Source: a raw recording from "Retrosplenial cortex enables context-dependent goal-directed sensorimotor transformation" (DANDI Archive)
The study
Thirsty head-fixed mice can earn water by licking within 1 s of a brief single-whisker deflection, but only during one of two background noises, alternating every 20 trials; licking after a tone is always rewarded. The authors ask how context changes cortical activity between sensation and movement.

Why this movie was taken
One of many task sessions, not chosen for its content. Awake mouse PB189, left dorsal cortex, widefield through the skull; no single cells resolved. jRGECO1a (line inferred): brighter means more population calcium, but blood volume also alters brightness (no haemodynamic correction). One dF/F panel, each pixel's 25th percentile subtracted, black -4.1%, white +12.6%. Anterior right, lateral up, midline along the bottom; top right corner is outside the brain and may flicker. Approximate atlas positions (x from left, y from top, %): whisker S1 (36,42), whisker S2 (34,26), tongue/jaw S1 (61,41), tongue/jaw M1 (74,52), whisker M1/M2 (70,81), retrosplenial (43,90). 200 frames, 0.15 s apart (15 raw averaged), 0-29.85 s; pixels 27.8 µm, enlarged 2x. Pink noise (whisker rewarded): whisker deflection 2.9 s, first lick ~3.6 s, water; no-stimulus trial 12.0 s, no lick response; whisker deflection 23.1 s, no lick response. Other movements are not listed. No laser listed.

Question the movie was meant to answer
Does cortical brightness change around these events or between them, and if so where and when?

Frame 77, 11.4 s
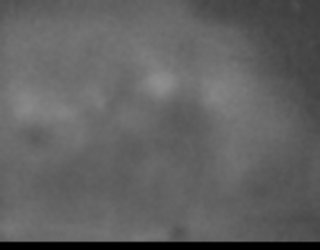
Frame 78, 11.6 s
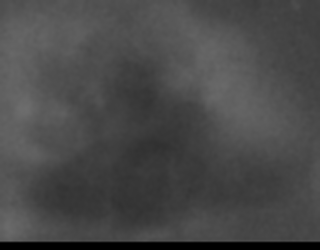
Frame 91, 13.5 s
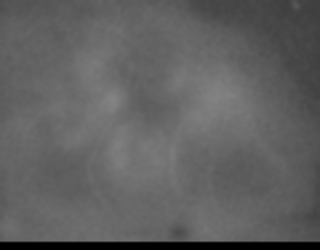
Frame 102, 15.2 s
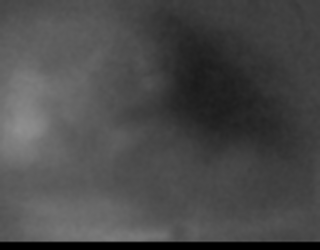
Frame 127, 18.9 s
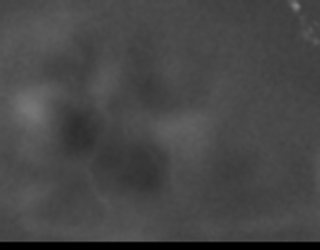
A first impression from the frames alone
Burst-then-pause motif: compact face S1 bursts of one or a few frames are repeatedly followed by local silence. Seen: probable nose/lip S1 lights at 11.4 s, central cortex drops at 11.6 s and a deep trough follows by 12.0 s. Face S1 flashes at 15.3 s and lies below -2% one frame later. It flashes at 18.8 s, is gone at 18.9 s, and small neighbouring dips remain. It lights at 24.0 s, then sits at or near the floor by 24.6 s. It rebounds to about 4% at 25.5 s, collapses next frame and joins the trough by 26.1 s. It bursts again inside the pause at 26.4 s and is at the floor one frame later. It flashes at 29.4 s with a shallow dip at 29.6 s. Inference: a synchronous volley may recruit inhibition or afterhyperpolarisation and push the same territory into a Down-like state, so face S1 could act as a trigger or pacemaker. Established: Up/Down slow waves behave this way, and some transgenic calcium-indicator lines show interictal-like bursts followed by suppression, which must be excluded. The earlier notes describe bursts mainly as movement or rebound, not as events that predict the next pause.

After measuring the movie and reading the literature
Brief face-cortex flashes often precede quiet spells
In one half-minute of a mouse's brain activity, 9 of 11 brief flashes in a probable face-touch area were followed within a second by lower signal than before, but neighbouring areas dipped too and often first, and other recordings did not clearly repeat it.

The tests that would decide mechanism (LFP, spikes, orofacial video, whole sessions) could not be run here, and three tests came out against the claim: no significant local effect once the global signal is removed, no relation between flash size and pause depth, and no asymmetry when frames are averaged in pairs.

What is seen is narrower. Late in this clip, with no recorded licking response to two trials, lateral cortex flickered between bright and dark patches. A compact spot in presumed nose/lip cortex repeatedly flashed for a frame or two. At 15.3 s it reached 4% and was at -1 to -2% one frame later; at 18.75 s it fell from 5% to about -2% in two frames. Over 11 detected flashes, 9 were followed by lower signal than before (5 of 7 non-overlapping), more than phase-randomised surrogates give (p=0.003-0.005). Five of six deep troughs followed a flash, against 38% of random moments. The 29.4 s example fails, and the brightest flash, at 21.75 s, has no pause.

The signal is probably neural: the tdTomato clip never falls more than 1.2% per frame here, against 5.4%. Each picture averages 15 raw frames, which cannot create an undershoot but hides order within 0.15 s. Subtracting the 25th percentile shifts levels only, and the display floor clips the deepest troughs. Excerpting half a minute from one session could make a chance cluster look like a motif, and the effect weakens to p=0.06 when only 15-30 s is used.

The face area is not a supported trigger. Whisker S1, S2 and mouth motor cortex show the same asymmetry at their own peaks; in 9 of 11 events another area was already low by the flash; face tends to follow whisker and visual cortex in lagged correlation. Of four testable movies, one other mouse repeats it weakly; the same mouse's other session, a third mouse and the control do not.

The most economical reading, inferred, is Up/Down-like alternation in a low-engagement stretch. The nearest paper I opened shows such transitions in quiet wakefulness and that inhibitory cells can drive them; evoked excitation followed by silence is also known in awake mice. Small face movements remain a serious rival, and interictal-like events are less likely but unscreened. The passages I read of the source paper do not describe this. I score it low: an ordinary kind of event, not a demonstrated mechanism.

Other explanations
1. Small orofacial movements make the flash and their ending the fall: about 20%. For: location; no movement log. Against: ending a movement need not take signal below its earlier level, and other areas are often already low. Untested; the authors tracked jaw, whisker, pupil and nose.

2. Chance and post-hoc selection: about 12%. For: 5 of 7 non-overlapping events, no effect in paired frames, weaker in later windows, no clear repeat in 4 movies. Against: surrogate and random-time tests.

3. Interictal-like events of a calcium-indicator line: about 5%. Published events exceed 10% dF/F and are stereotyped, in GCaMP6 lines; here peaks are about 0.5-5.6% and variable in shape. Untested without LFP.

4. Face S1 as causal trigger or pacemaker: about 2%. Timing, lack of specificity and no size-depth relation argue against it.

5. Blood, motion or illumination as main cause: about 1%. tdTomato changes are too small and slow in this area.

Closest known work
NEAREST: PMC5444901 (opened, passages). Awake head-fixed mice in quiet wakefulness show frequent Up/Down transitions, and PV and SST cells can drive them. Same alternation and the mechanism the reader proposed; it uses electrophysiology and optogenetics, not widefield face-area events. Left as new: only the description of a focal flash before a shared dip in face/whisker/mouth cortex, in one movie.

PMC10328504 (opened, passages): deep cortical stimulation in awake mice gives brief excitation, about 125 ms silence, rebound. Same order; evoked and shorter.

PMC10015011 (opened, passages): local waves in awake mouse cortex by voltage imaging, with phases read as transient sleepiness. Same scale; no burst-then-pause count in passages read.

PMC12632314 (opened, passages): cites spontaneous local sleep in awake rodents and induces ON/OFF periods.

PMC7026117 (opened, passages): spontaneous regional motifs in somatosensory cortex; not about later silence.

PMC5604087 (opened, passages): interictal-like events in GCaMP6 mice; larger and stereotyped.

PMC6181368 (opened, passages): jRGECO1a kinetics only.

PMC6342525, PMC5401891 (abstracts only): local sleep in sensory cortex; slow waves in resting wakefulness.

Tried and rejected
- Whole-clip rise-only test (p<0.001): the clip is non-stationary, so repeated on the later stretch.
- Size-depth relation: rho -0.62 in a check, gone with the 11 events (-0.13) or 7 non-overlapping (+0.21). Withdrawn.
- Local effect beyond the global signal: not significant.
- Face as leader: rejected by lags.
- Single rhythm/pacemaker: power spread over bands (0.27, 0.18, 0.23), but 19 s is short.
- Averaging: pairing frames removes the asymmetry. The raw 100 Hz frames were not available, so burst and pause times below 0.15 s are untested.
- Duplicates, corner flicker and tdTomato-like changes do not explain the flashes.
- Could not run: video, pupil, LFP, spikes, whole sessions, epileptiform screen.
- Searches for perioral spike-wave and widefield local sleep in mouse gave no direct match.

